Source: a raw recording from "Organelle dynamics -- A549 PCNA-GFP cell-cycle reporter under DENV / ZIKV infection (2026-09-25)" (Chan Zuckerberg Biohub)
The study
Live A549 human lung adenocarcinoma cells, endogenously tagged with PCNA-GFP, are left uninfected or infected with Dengue or Zika virus at MOI 5 (70,000 cells seeded per well) and imaged in 3D on the mantis correlative label-free and light-sheet microscope. The collection follows organelle and cell-cycle dynamics under infection, with 33 fields for each of the three conditions.

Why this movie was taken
It is one field of the uninfected control, well C2. Left panel: PCNA-GFP in white, a reporter of DNA replication foci (S phase). Right panel: label-free phase of the same field, one plane. There are 91 frames, 30 min apart, from 3 h to 48 h after the other wells were infected; 0.227 µm per pixel. Fluorescence is a projection that may not span the whole cell depth, reduced in size and shown with gamma 0.55 and fixed contrast; the brightest parts can saturate. Bleaching, drift and focus are not corrected. No channel reports infection, and virtual stains are not shown. Fields of one well can overlap, so they are not independent replicates. The field was not chosen for its content and may be uneventful.

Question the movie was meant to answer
How do PCNA signal and cell appearance behave over time without virus, as a baseline for the infected wells?

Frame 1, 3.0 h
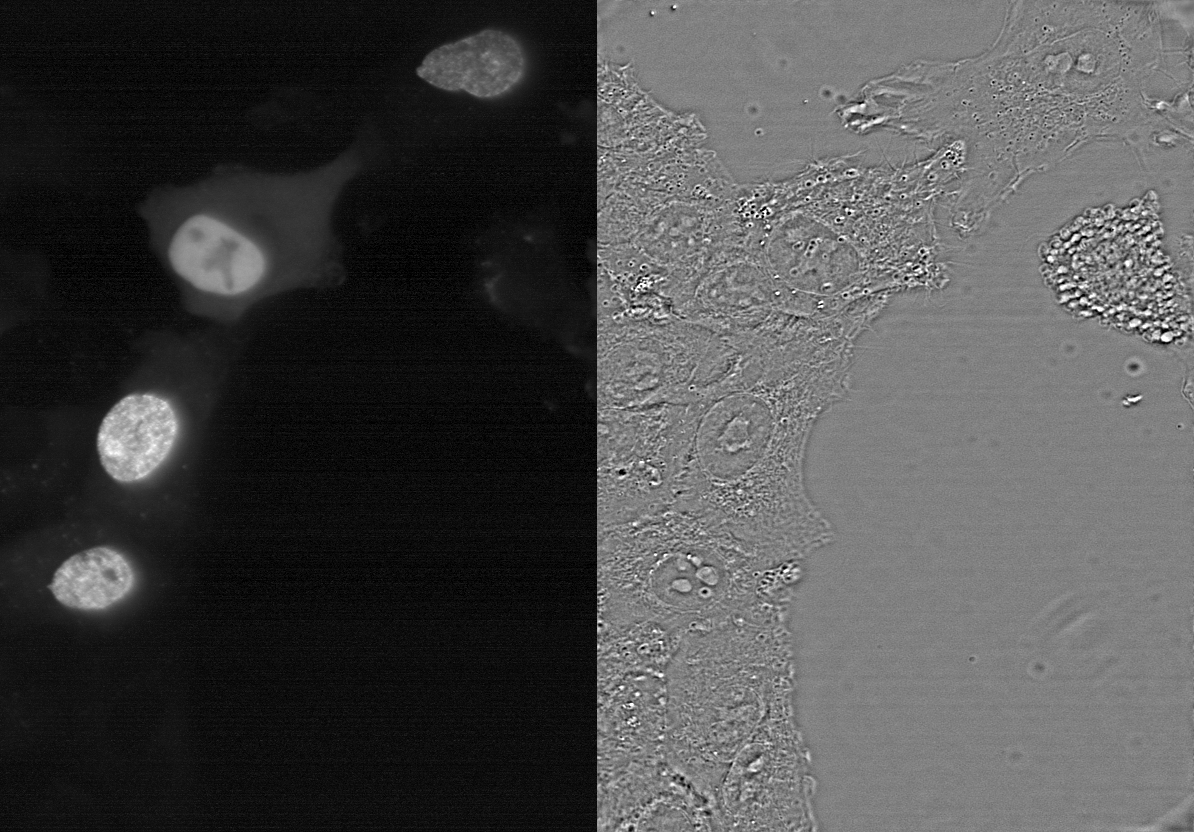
These A549 cells, an alveolar-type lung carcinoma line, form an epithelial sheet with a free edge facing bare substrate, and they carry GFP on their own PCNA. PCNA is the sliding clamp that tethers DNA polymerases to the template. Outside S phase it is mostly diffuse in the nucleus; as replication proceeds, clamps load at clustered forks and form foci, typically fine and widespread early, perinuclear and perinucleolar in mid S, and fewer and larger late. With no virus here, the movie should show how these cells cycle, move and age under imaging alone.

The culture is asynchronous. Two neighbouring cells near the sheet edge are replicating DNA, their nuclei densely textured with PCNA, probably in early to mid S. A dimmer, tapered nucleus in the spread cell beyond the sheet is also grainy, so it too is probably in S phase. The cell above the replicating pair holds PCNA smoothly throughout its nucleus, excluded from nucleoli and with some in its cytoplasm, which fits G2 or G1; its next transition should tell which. Several nuclei visible in phase show almost no PCNA, so those cells may be quiescent, in G1 or untagged. One isolated cell is packed with refractile vesicles, possibly lipid-laden or stressed.

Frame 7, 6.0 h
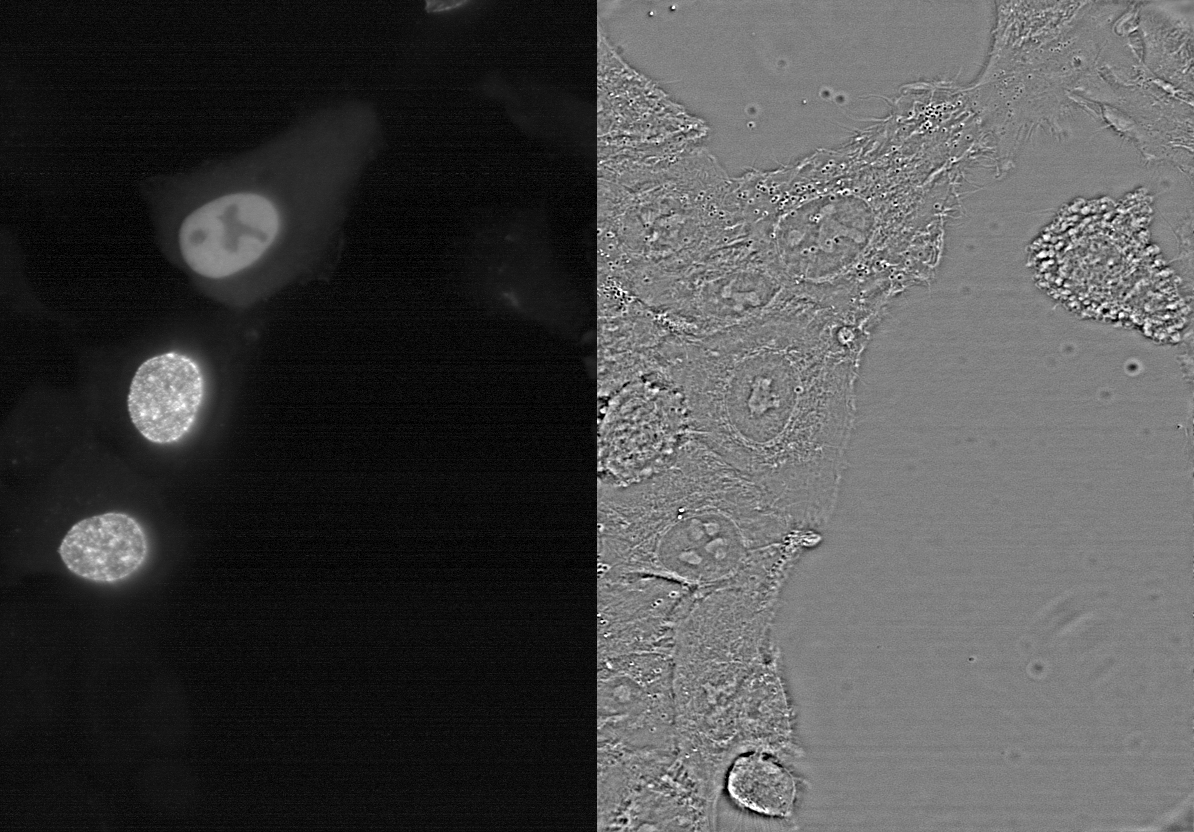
The replicating pair is advancing through S phase as clamps unload from finished replicons and load at later-firing ones. In the upper cell, the fine PCNA texture resolves into sharper foci from about 4.5 h, many lining the nuclear rim by 6 h, which fits entry into mid S, when peripheral heterochromatin replicates. In its lower neighbour the foci likewise become coarser and more distinct. The smooth nucleus forms no foci and does not divide, so G1 and G2 both remain possible.

Two dim cells pass through mitosis in the same hour. In phase, a cell at the lower sheet edge retracts by 5.5 h with a bar across its middle, probably the metaphase plate, and by 6 h its faint PCNA lies in two rounded bodies, so it has divided. Another, deeper in the sheet, is round with a similar bar at 5.5 h and covered in bleb-like granules at 6 h, which fits the cortical blebbing common at mitotic exit. Neither shows appreciable PCNA although both are cycling, so low or absent tagging explains their darkness better than quiescence.

The tapered-nucleus cell migrates almost out of view, its foci still present.

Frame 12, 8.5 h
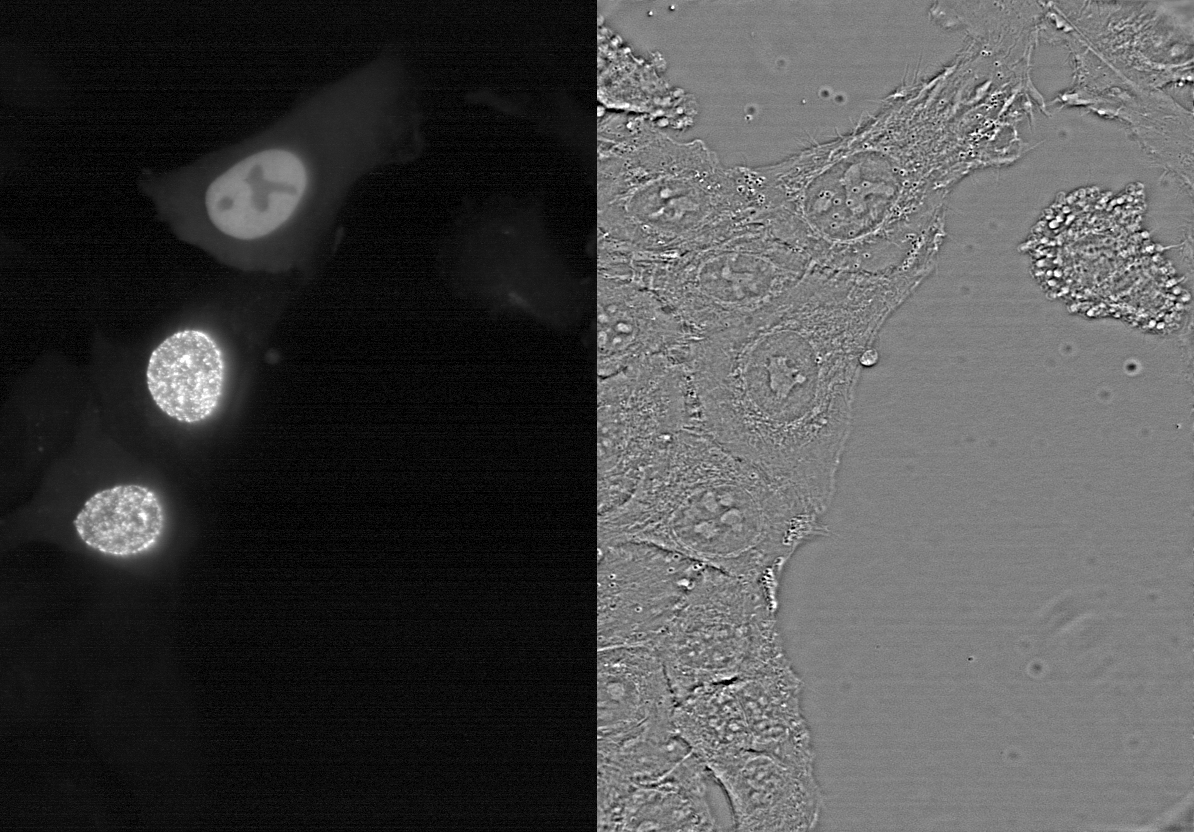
Cells in the sheet keep dividing while the replicating pair stays in S phase. In the lower sheet an elongated cell retracts onto adhesion fibres at 7 h, becomes two rounded bodies by 7.5 h, and its daughters flatten by 8-8.5 h. The fibres probably preserve anchorage for respreading. Its faint PCNA also splits into two weak patches, so this dim cell is cycling, which supports low tagging over quiescence.

The two bodies left by the division at the lower edge flatten by 6.5 h. The granular cell deeper in the sheet respreads without fragmenting and its blebs subside, as expected after mitotic exit. A cell at the upper edge rounds on retraction fibres at 8 h and blebs at 8.5 h, probably likewise.

The pair retains numerous internal and rim foci, which keep sharpening, without large late-S foci. All nuclei dim together by roughly a quarter at 8 h and recover by 8.5 h, so that is an imaging fluctuation and not a change in PCNA. The smooth nucleus forms no foci, slightly favouring G1.

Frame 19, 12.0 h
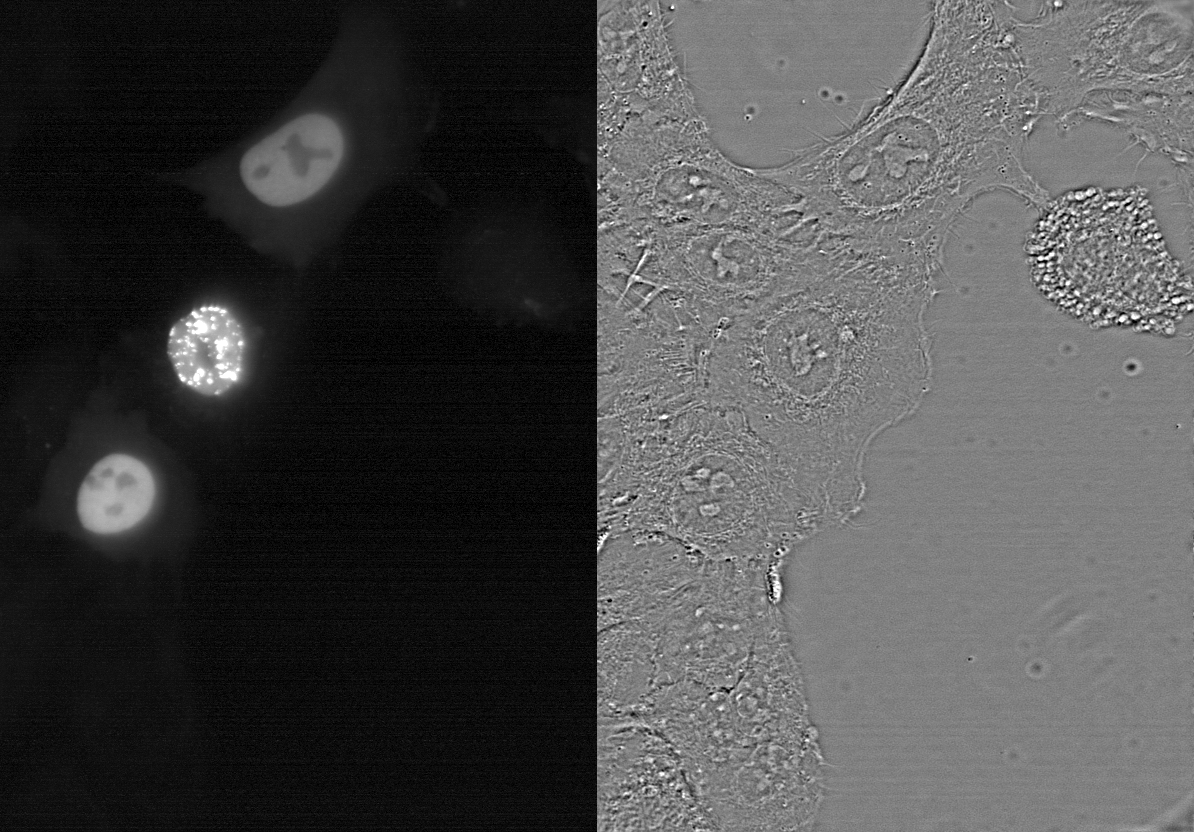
The lower replicating cell completes S phase, and its neighbour enters late S. In the lower nucleus, numerous foci coarsen into fewer, larger ones by 10 h, as remaining replication concentrates in late-firing heterochromatin. By 10.5 h nearly all of them have gone, leaving a few faint specks that fade after 11 h, and PCNA fills the nucleoplasm evenly around dark nucleoli. Clamps have unloaded as the last forks terminated, within about half an hour for most of them, and the cell has entered G2. The upper cell reaches the coarse pattern at 11-12 h, with a diffuse pool reappearing between its foci, so the lower cell finishes first.

The new G2 nucleus resembles the persistently smooth one, so texture alone cannot separate G1 from G2. Nine hours without division still favours G1, or a stalled G2.

The replicating cells' margin spreads onto bare substrate, showing that protrusion continues during S and G2. The blebbing cell at the upper edge flattens without fragmenting, consistent with mitotic exit, though I cannot resolve its daughters.

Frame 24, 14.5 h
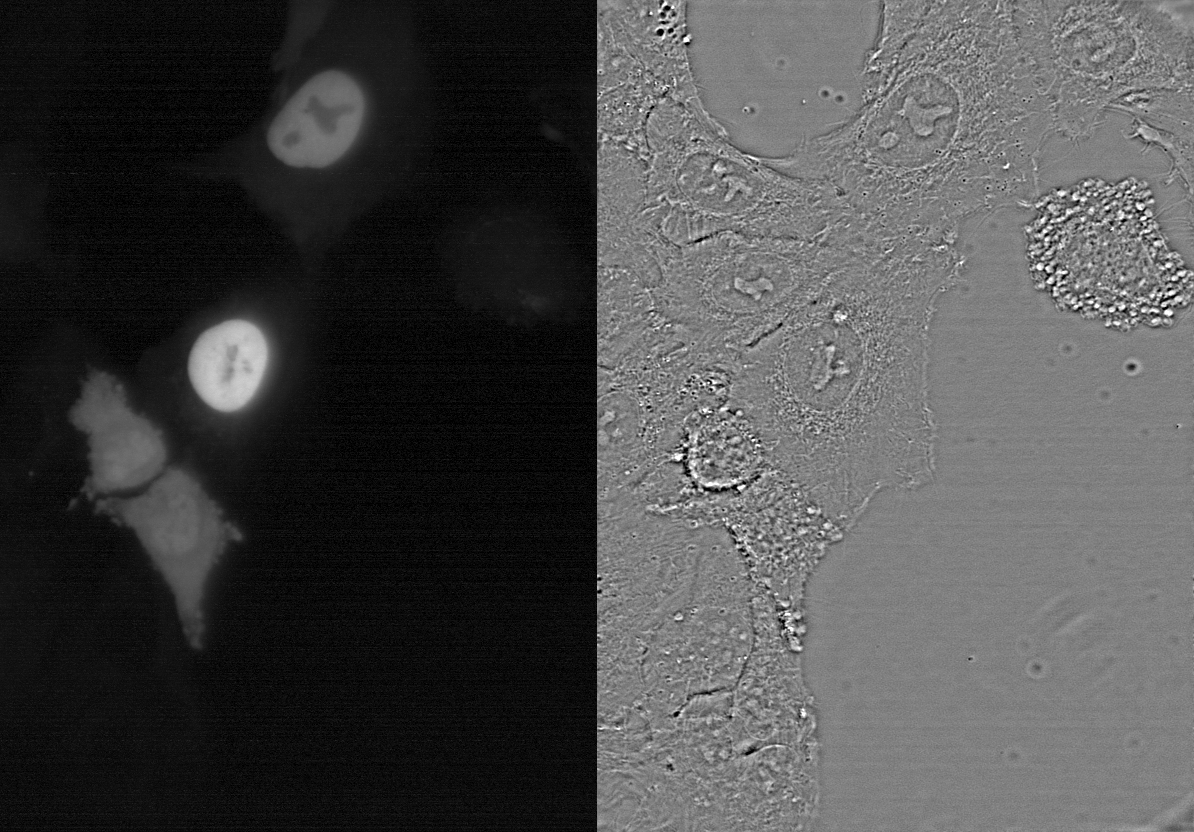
The lower of the replicating pair completes the cycle by dividing, while its upper neighbour finishes S phase. The lower cell still has a closed nucleus with nucleoli at 13 h; by 13.5 h it is rounded and PCNA fills the whole cell, so its nuclear envelope has broken down and the clamp pool has dispersed. This dilution explains the dimming without PCNA loss. By 14 h two blebbing daughters are separate, and by 14.5 h they begin respreading. PCNA is still largely cytoplasmic, with only a faint nuclear concentration in the lower daughter, so nuclear import is probably just restarting. G2 lasted roughly 2 h from the last visible focus, or about 3 h from the loss of most foci; HeLa cells timed from the last focus take about 2.2 h (PMC3447815).

The upper cell loses nearly all its late foci between 12 and 12.5 h. A few specks, mostly at the nuclear rim, persist to 13 h, probably the last forks, before PCNA turns smooth: it is now in G2.

The persistently smooth cell has outlasted this G2 severalfold, strengthening G1 or arrest.

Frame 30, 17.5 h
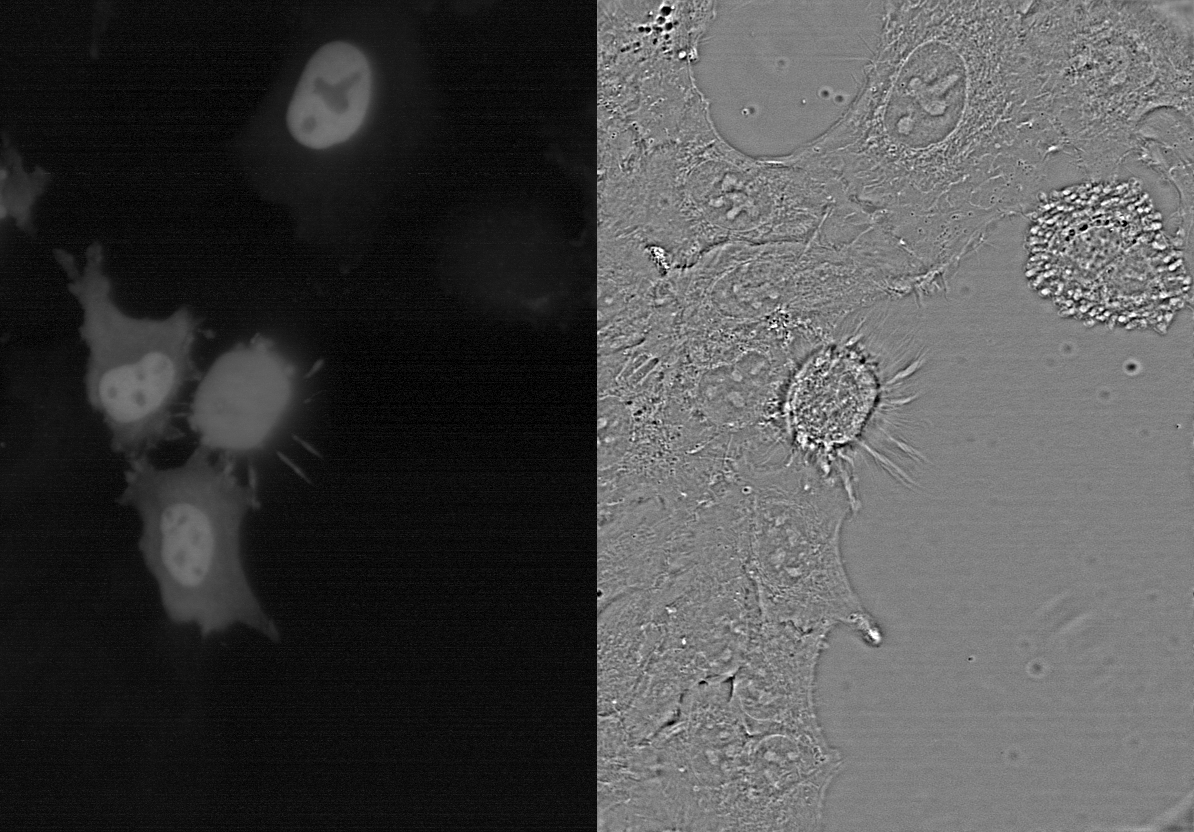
The second of the replicating pair enters mitosis, while the first cell's daughters rebuild their nuclei in G1. The upper cell keeps PCNA in a closed, smooth nucleus through 16.5 h. By 17 h it has rounded and PCNA fills the whole cell, so its envelope has broken down after roughly 3.5 h of G2. A faint PCNA-poor band across its middle, matched by a bar in phase, is probably the metaphase plate: replicated chromatin no longer carries clamps. At 17.5 h it is still one body, its surface rougher, and I cannot see chromosome separation. Its broad lamella has withdrawn, leaving PCNA-containing retraction fibres on the substrate it had covered.

The daughters import PCNA gradually: nuclear signal climbs above the cytoplasm from 15 h as dark nucleoli re-form, yet much remains cytoplasmic three hours later. Both respread without foci, fitting early G1. The upper one extends a long protrusion, then partly retracts it.

The persistently smooth nucleus is unchanged.

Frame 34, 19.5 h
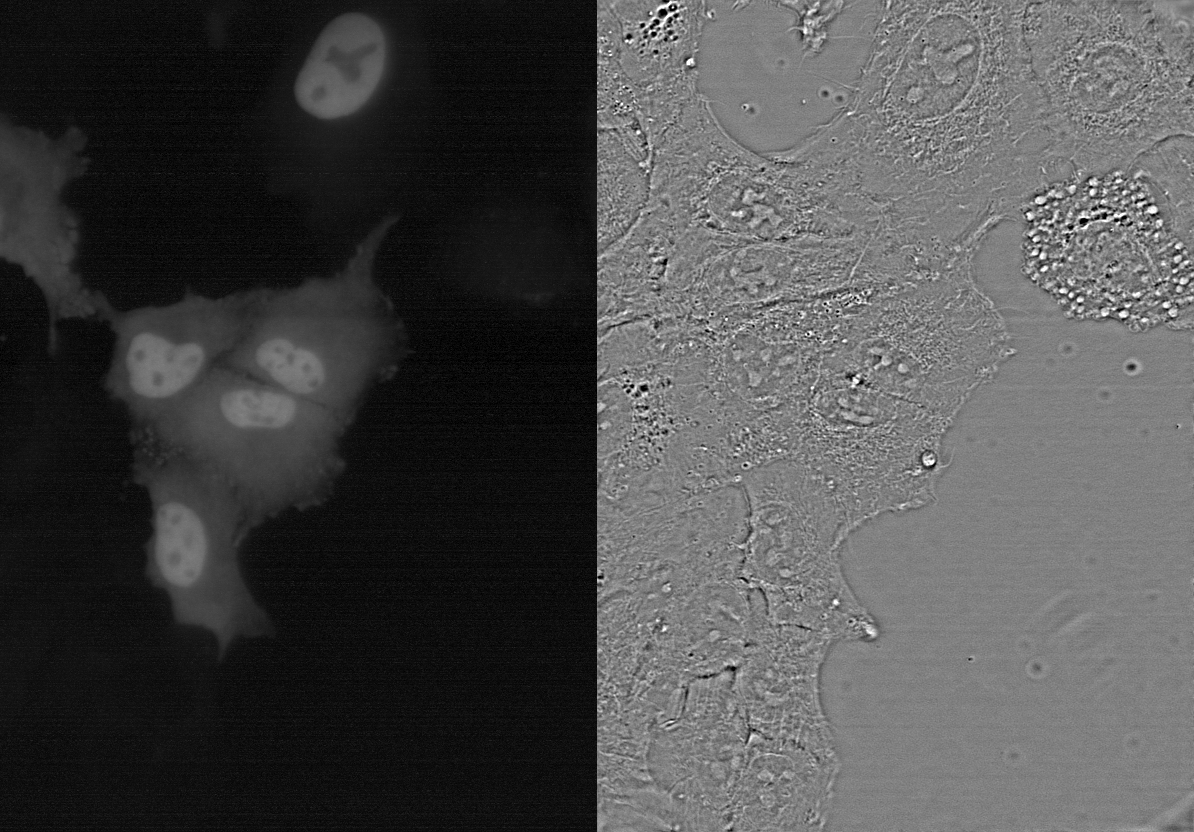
The second replicating cell completes mitosis and its two daughters enter G1. The plate-like band of 17 h is followed by a single, rougher body at 17.5 h and by two separate cells with re-forming nuclei at 18 h, so furrowing and envelope assembly finish within the last 30 min. PCNA already exceeds the cytoplasm in both nuclei at 18 h and climbs to 19.5 h, showing that import has resumed. Several small PCNA-poor spots in each nucleus give way to fewer, larger ones, probably nucleoli assembling and fusing.

Both daughters respread quickly. Blebs cluster on their outer margins at 18 h, then largely subside as lamellae reclaim the bare substrate, probably anchored along the retraction fibres. The upper one extends a ruffling lobe, then a tapered protrusion along the sheet edge. Their nuclei remain close to the new cell boundary; a bright phase granule there could be a midbody remnant.

The older daughters still lack foci 5.5 h after division, fitting G1. The persistently smooth nucleus also remains focus-free. Another PCNA-positive cell pushes a lamella into view at the field border, its nucleus still outside.

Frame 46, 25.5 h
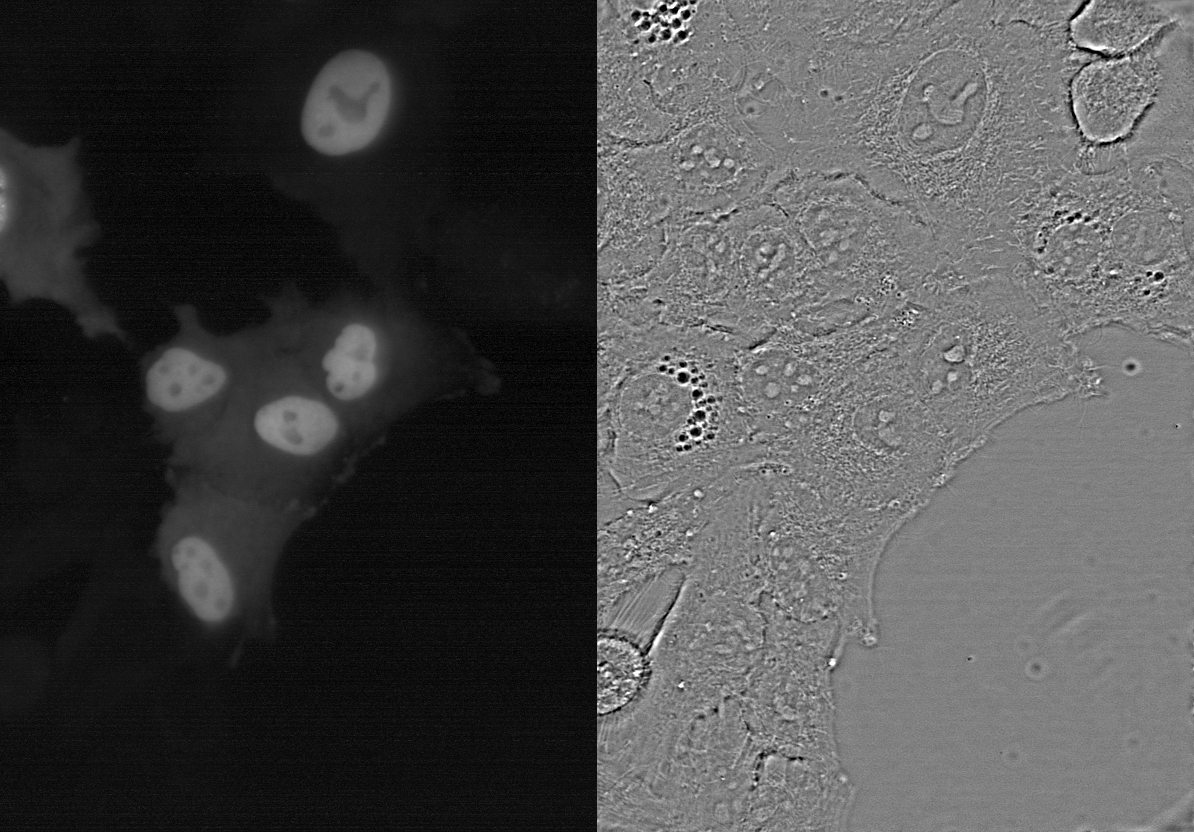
The four tagged daughters remain in G1, rebuilding their nuclei and gathering PCNA without loading it into visible foci. The younger pair's nuclei brighten relative to their cytoplasm, probably through continued import and synthesis, although spreading also thins the cytoplasm. The lower nucleus rounds up as its slit-like nucleolar regions become compact, while its sister stays lobed. The older pair remains focus-free about 11.5 h after division, so G1 here is long. The tagged cell at the field border, inside the sheet, brings a bright, granular nucleus partly into view, possibly in S phase.

The persistently smooth nucleus covers about 320 µm², roughly twice these known G1 nuclei (145-180 µm²) and more than the first pair in G2 (215-270 µm²), so G2 arrest or a polyploid state is plausible beside a long G1.

Low-PCNA cells keep cycling. In the upper sheet one holds two separated chromosome masses at 22 h, a view of anaphase or telophase, and its neighbour splits at 23.5 h. A cell near the upper edge rounds at 25 h and is a rounded pair at 25.5 h, when another rounds on fibres in the lower sheet. Neighbours close a gap in the sheet, and the vesicle-laden cell flattens against it with fewer visible vesicles, arguing against death.

